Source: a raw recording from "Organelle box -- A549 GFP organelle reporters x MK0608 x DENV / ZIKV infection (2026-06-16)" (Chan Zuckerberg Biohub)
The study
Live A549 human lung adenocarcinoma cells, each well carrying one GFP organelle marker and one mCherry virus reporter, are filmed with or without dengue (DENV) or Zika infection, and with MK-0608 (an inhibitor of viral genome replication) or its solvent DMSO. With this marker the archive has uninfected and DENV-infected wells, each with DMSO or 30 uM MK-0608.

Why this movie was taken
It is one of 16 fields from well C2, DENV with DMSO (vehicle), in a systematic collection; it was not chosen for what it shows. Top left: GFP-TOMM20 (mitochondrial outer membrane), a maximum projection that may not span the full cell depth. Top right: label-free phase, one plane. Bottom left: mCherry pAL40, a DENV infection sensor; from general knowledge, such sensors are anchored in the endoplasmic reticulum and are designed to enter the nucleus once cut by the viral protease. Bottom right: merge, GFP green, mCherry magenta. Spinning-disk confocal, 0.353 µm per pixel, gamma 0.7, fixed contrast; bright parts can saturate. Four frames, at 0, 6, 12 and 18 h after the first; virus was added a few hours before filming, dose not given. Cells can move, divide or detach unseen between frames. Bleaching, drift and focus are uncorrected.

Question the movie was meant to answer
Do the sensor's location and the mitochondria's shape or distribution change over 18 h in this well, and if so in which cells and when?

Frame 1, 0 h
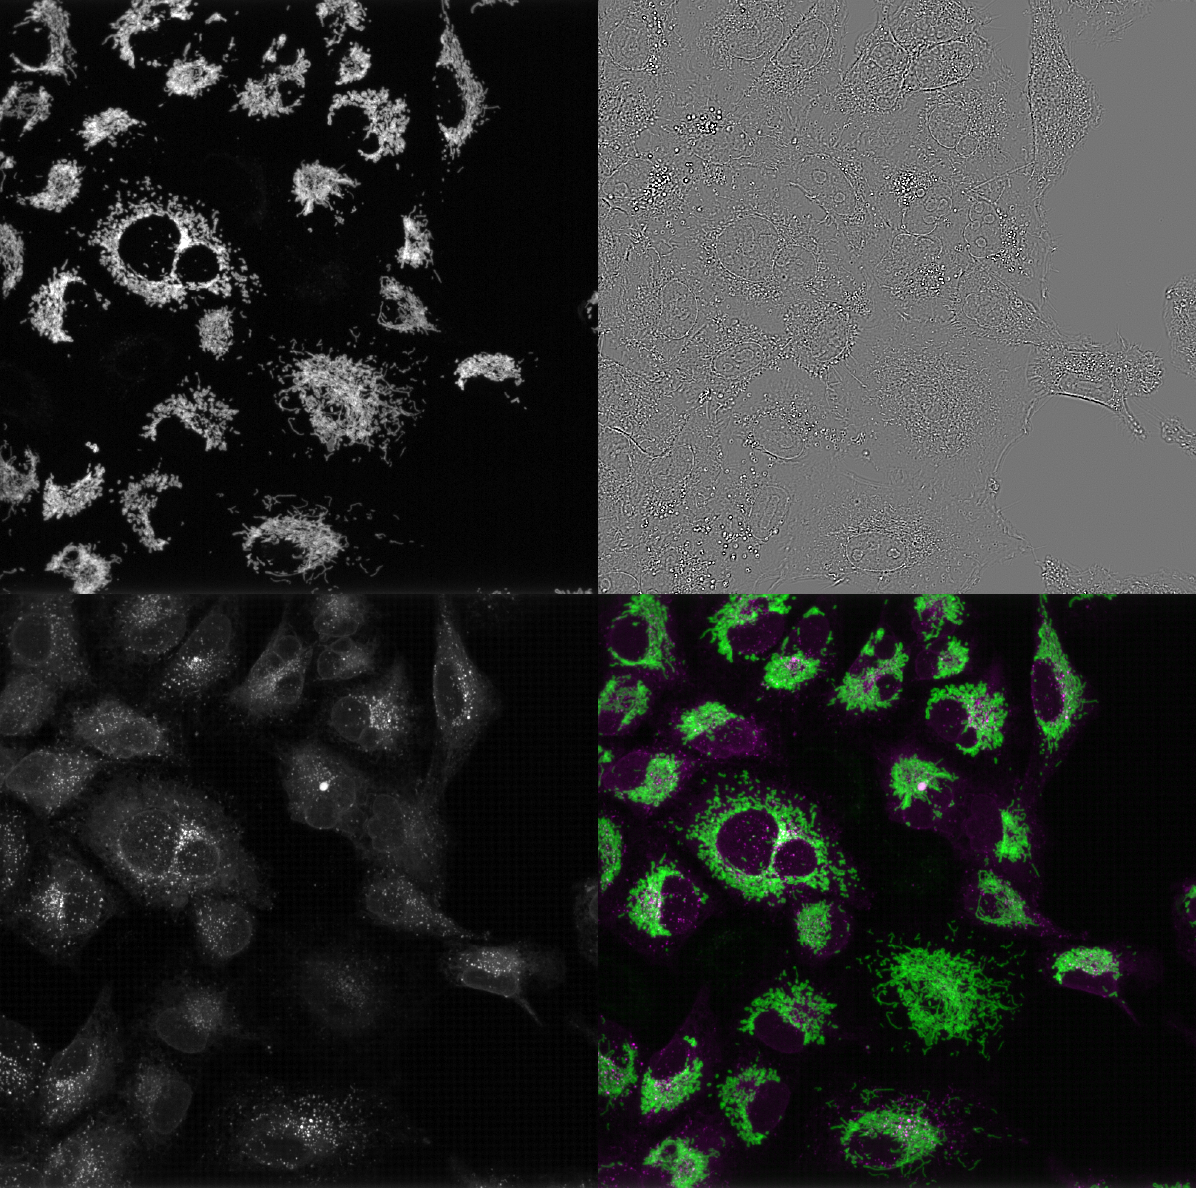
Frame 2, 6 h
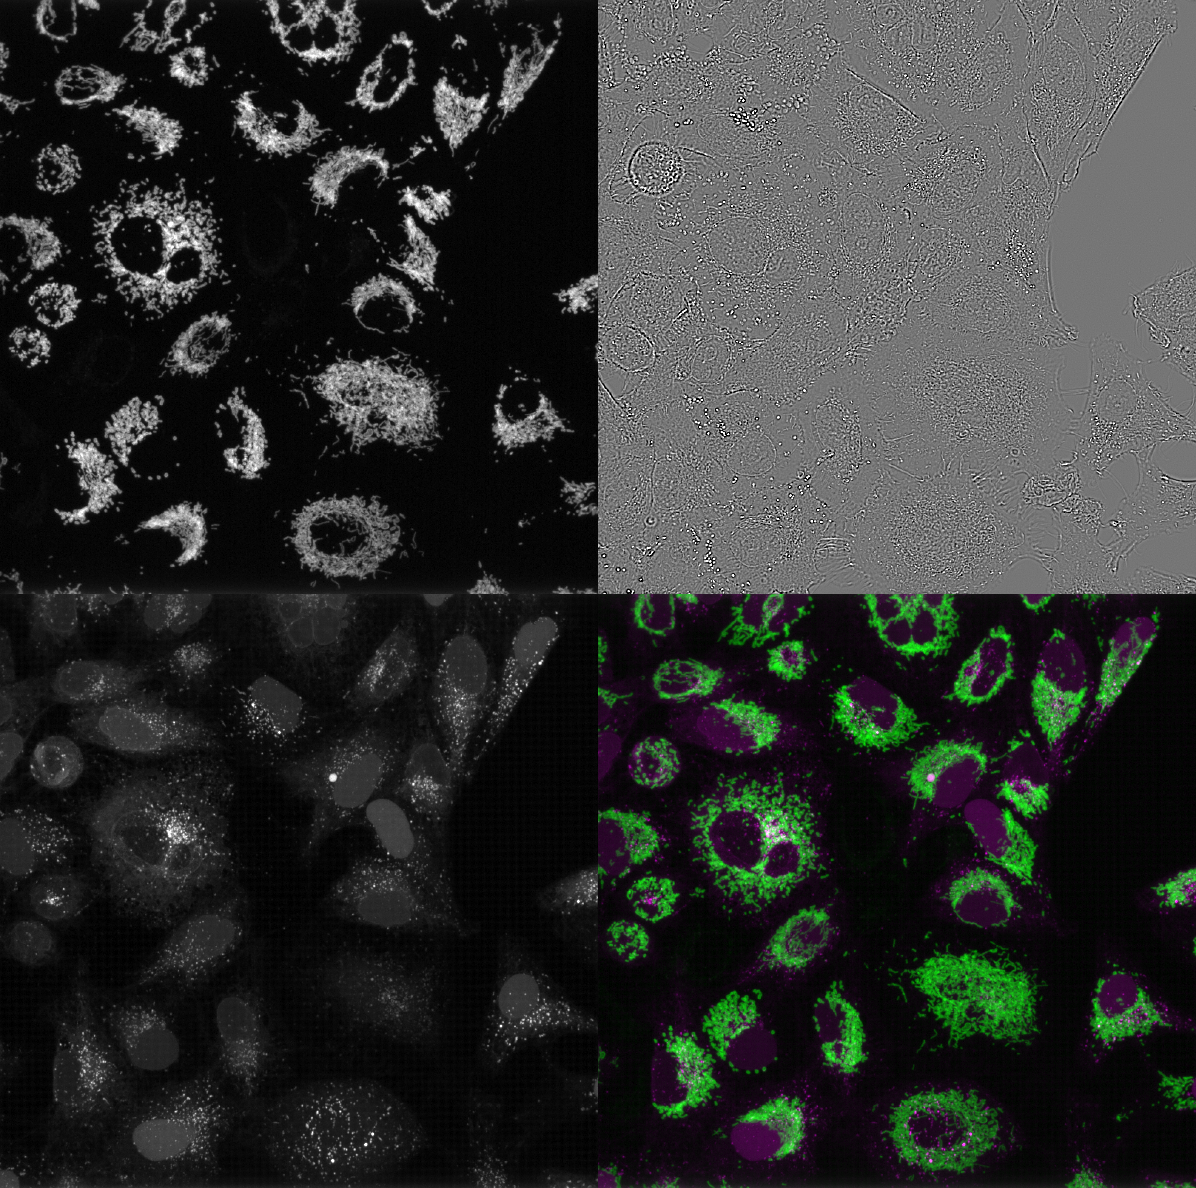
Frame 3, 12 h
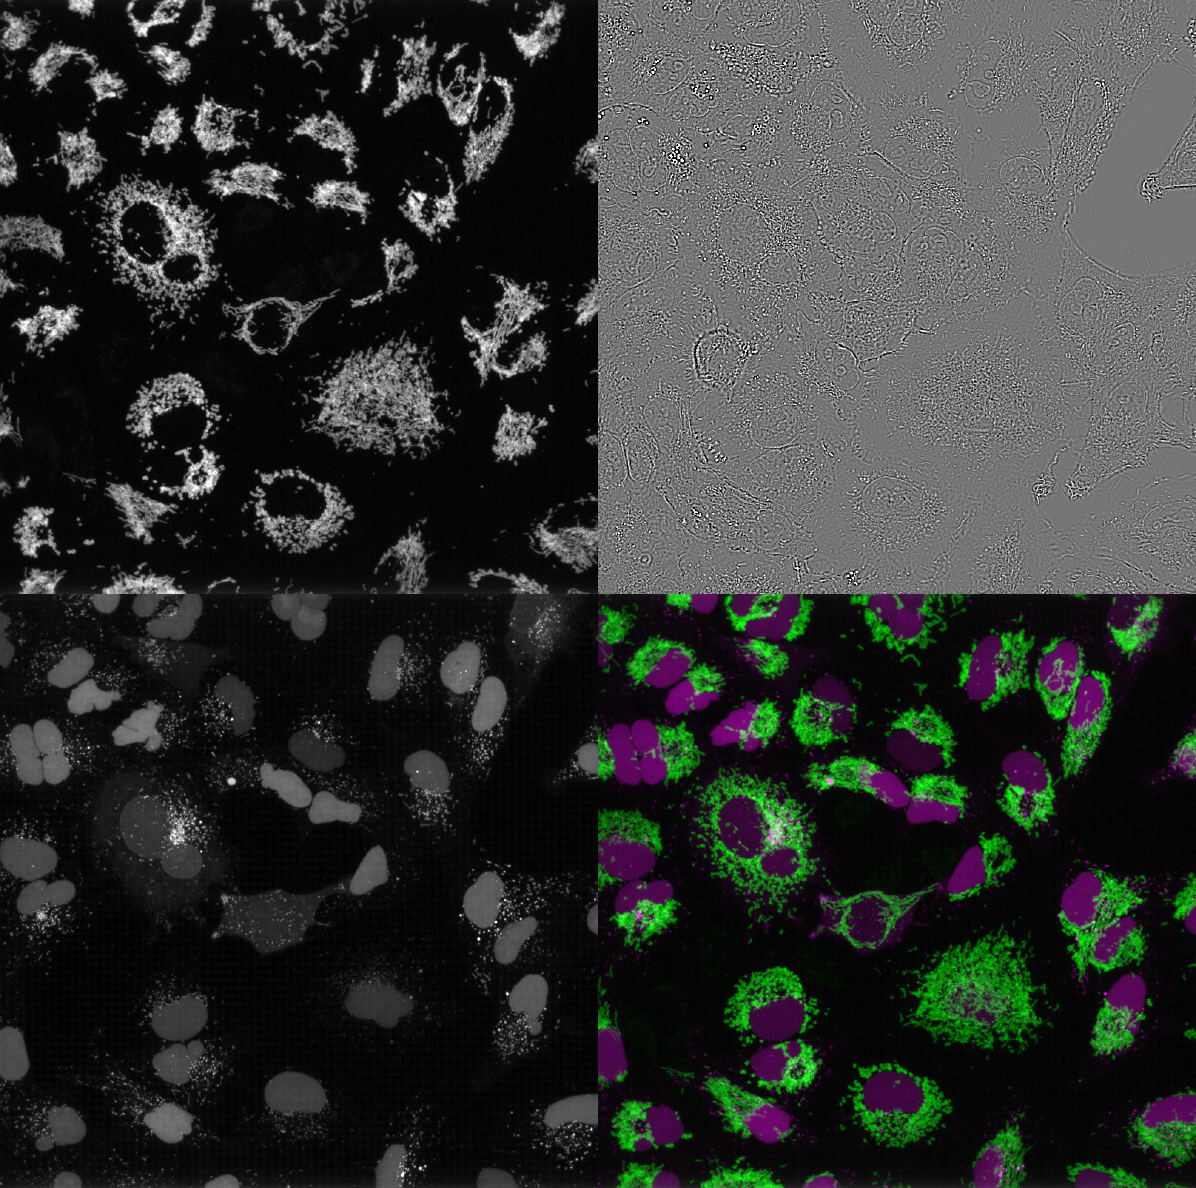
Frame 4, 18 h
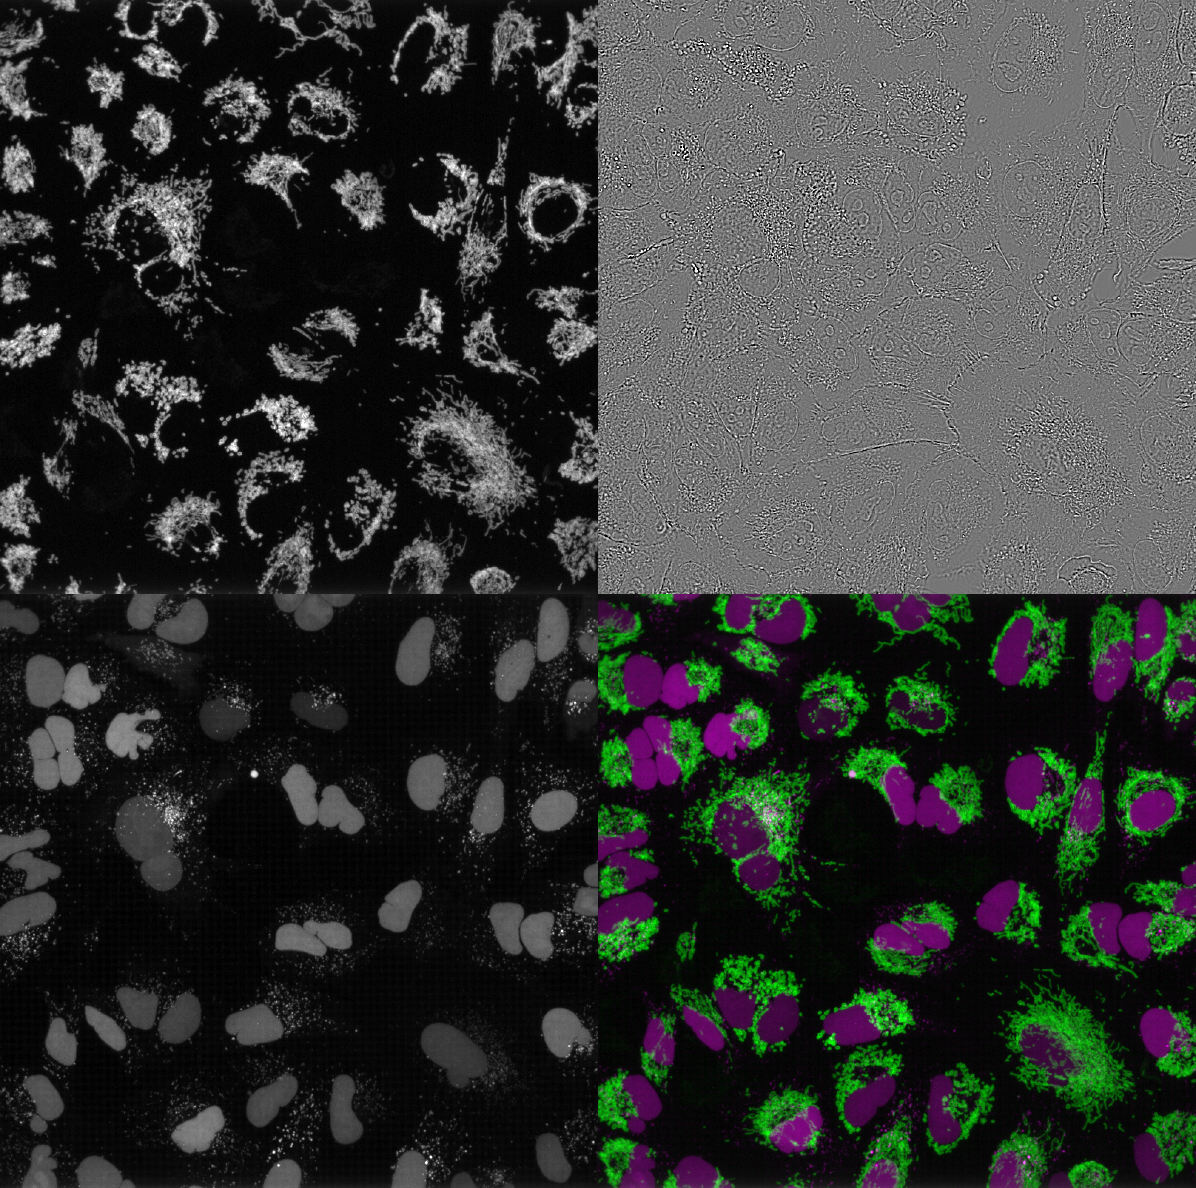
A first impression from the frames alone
One cell holds smooth sensor equally in cytoplasm and nucleus, then a filled nuclear pair lies near its place. Seen: at 12 h this cell alone shows bright, smooth mCherry with no nuclear rim across cytoplasm and nucleus, while nearly all neighbours are nucleus-filled. Its mitochondria are long, thin threads reaching into the cell's tips. At 18 h it is gone as such, and two strongly filled nuclei flanked by mitochondria lie nearby. Established: uncut sensor on the ER should look reticular with a nuclear rim, and soluble nuclear proteins mix with the cytosol when the nuclear envelope opens in mitosis or ruptures. Inference: the sensor is probably already cut but not retained, because of recent mitotic exit, a leaky envelope or impaired import. If so, a nucleus-to-cytoplasm ratio would miss cells in which the protease is active. The identity link across 6 h is not secure.

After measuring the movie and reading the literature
Infection sensor spread evenly through one cell
One dengue-exposed cell had its red infection sensor spread evenly through the whole cell instead of gathered in the nucleus, perhaps because it was caught dividing, when the wall of the nucleus opens, but four time points cannot prove this.

The deciding tests (a DNA dye, minute-scale tracking, photobleaching, a blot) cannot be run on this movie, and the fate test that could be run does not favour division. What is secure is the distribution. By 12 h most cells in this dengue-exposed field hold the mCherry sensor in the nucleus. One does not: near (270,325) it is smooth across the cell, core/periphery ratio 1.17, below all 35 filled objects segmented in the frame (2.5-76). No rim is visible. It is not strictly alone, since a dim cell near (190,65) also has smooth cytoplasmic signal.

What state is it in? Phase shows no nuclear outline or nucleolus, and the edges are drawn in. Its phase grain, 39.2, exceeds all 74 filled nuclei in this movie, but 16 of 342 over four fields reach it and cytoplasm commonly does, so this is suggestive only. At 18 h a touching pair of filled nuclei lies 17 um away. The arrangement resembles new daughters, but 13 of 33 filled 12 h nuclei also have a touching pair that close. The lineage is therefore not shown.

Two cells elsewhere support mitosis better. In the MK-0608-treated infected field a round smooth cell is followed by two small filled nuclei at the same place. In C2_4 a filled nucleus is followed by a round smooth cell with a bright central band. One uninfected mitotic-looking cell instead has a dark plate. This fits established biology: membrane-bound sensor stays off chromosomes, whereas cut NLS-mCherry mixes when the envelope opens. Each is a single example.

Against it, of 7 smooth cells with a later frame, only 2 (including the target) precede a pair, 3 precede a single nucleus, 1 persists and 1 is unresolved. The target is not round, has long mitochondria and shows no plate. I put mitosis at about 50%. An interphase cell midway through cleavage, with compartments that happen to match, is 30%; leakage or poor import, which nucleoporin cleavage by the protease could cause, is 12%; projection or ill health, 8%. A projection could hide a nucleus in a thick cell, though neighbours are imaged alike.

The first reader's observation stands; that the sensor is cut but unretained is untested. The caveat that one-time nucleus-to-cytoplasm scoring can miss such a cell holds only if its sensor is cut. Mitotic mixing is expected of any soluble NLS protein. The record reports nothing on this, and the nearest opened paper, PMC9640912, has no text match for mitosis or diffuse signal.

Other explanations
1) Interphase cell part-way through sensor cleavage, where nuclear and cytoplasmic levels happen to match; about 30%. For: many 6 h cells are intermediate, for example (207,345) with nucleus 0.076 and cytoplasm 0.047, a possible predecessor; 3 of 7 smooth cells were followed by one filled nucleus. Against: no rim, little reticular texture, no nuclear outline in phase. 
2) Leaky or ruptured envelope, or impaired import, in interphase; about 12%. For: DENV/ZIKV protease is reported to act on nucleoporins (PMC7354628); a single nucleus refilling afterwards would fit. Against: 35 filled objects in the same frame retain the sensor. 
3) Optical or projection effect, or an unhealthy retracted cell; about 8%. For: a thick cell with signal above and below the nucleus would look uniform in a projection. Against: neighbours in the same image do not, and mitochondria look intact. Bleaching, drift or saturation would not change one cell only.

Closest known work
Nearest opened: PMC9640912 (keyword passages): ER-anchored, NLS-carrying DENV protease reporter imaged every 20 min; reporter moves to the nucleus in infected cells. Same sensor principle, different cells (U2OS). A search of its text for mitosis, mitotic, cell division, dividing and diffuse gave no match; its movies were not checked. What is left as new is only a single-cell example of diffuse sensor, of untested cause. 
PMC11203561 (opened by keyword): ER-to-nucleus sensor for a coronavirus protease; no mitotic dispersal in the passages returned. 
PMC7354628 (opened by keyword): DENV/ZIKV protease and nucleoporins; bears on the leaky-pore rival, different cells, no such sensor in passages read. 
PMC5697845 (not opened, abstract): DENV protease sensor with NLS-Cre. 
PMC2737149 (not opened, abstract): mitosis resets nucleo-cytoplasmic distribution of a nuclear factor; general parallel only.

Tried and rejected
Integrated mCherry before and after: inconclusive, because display is gamma-coded, apparently projected, and other cells also brighten. Automatic search for smooth mid-level objects: also caught weakly filled nuclei and missed small round cells, so candidates were picked by eye. Nuclear size after the smooth state: 2,040 and 2,047 px (C2_4, main) and 1,344 px (C2_8) against field medians 1,624, 1,567 and 1,532; no consistent sign. Phase texture as a test of nuclear absence: unusual for a nucleus but not specific. Nearby pair as proof of division: not discriminating. My first estimate for mitosis, 65%, was lowered to 50% after these checks. A projection could hide a nucleus beneath thick cytoplasm and raw z-slices were not available; excerpting to 6 h steps makes the lineage uncertain; no averaging was involved.

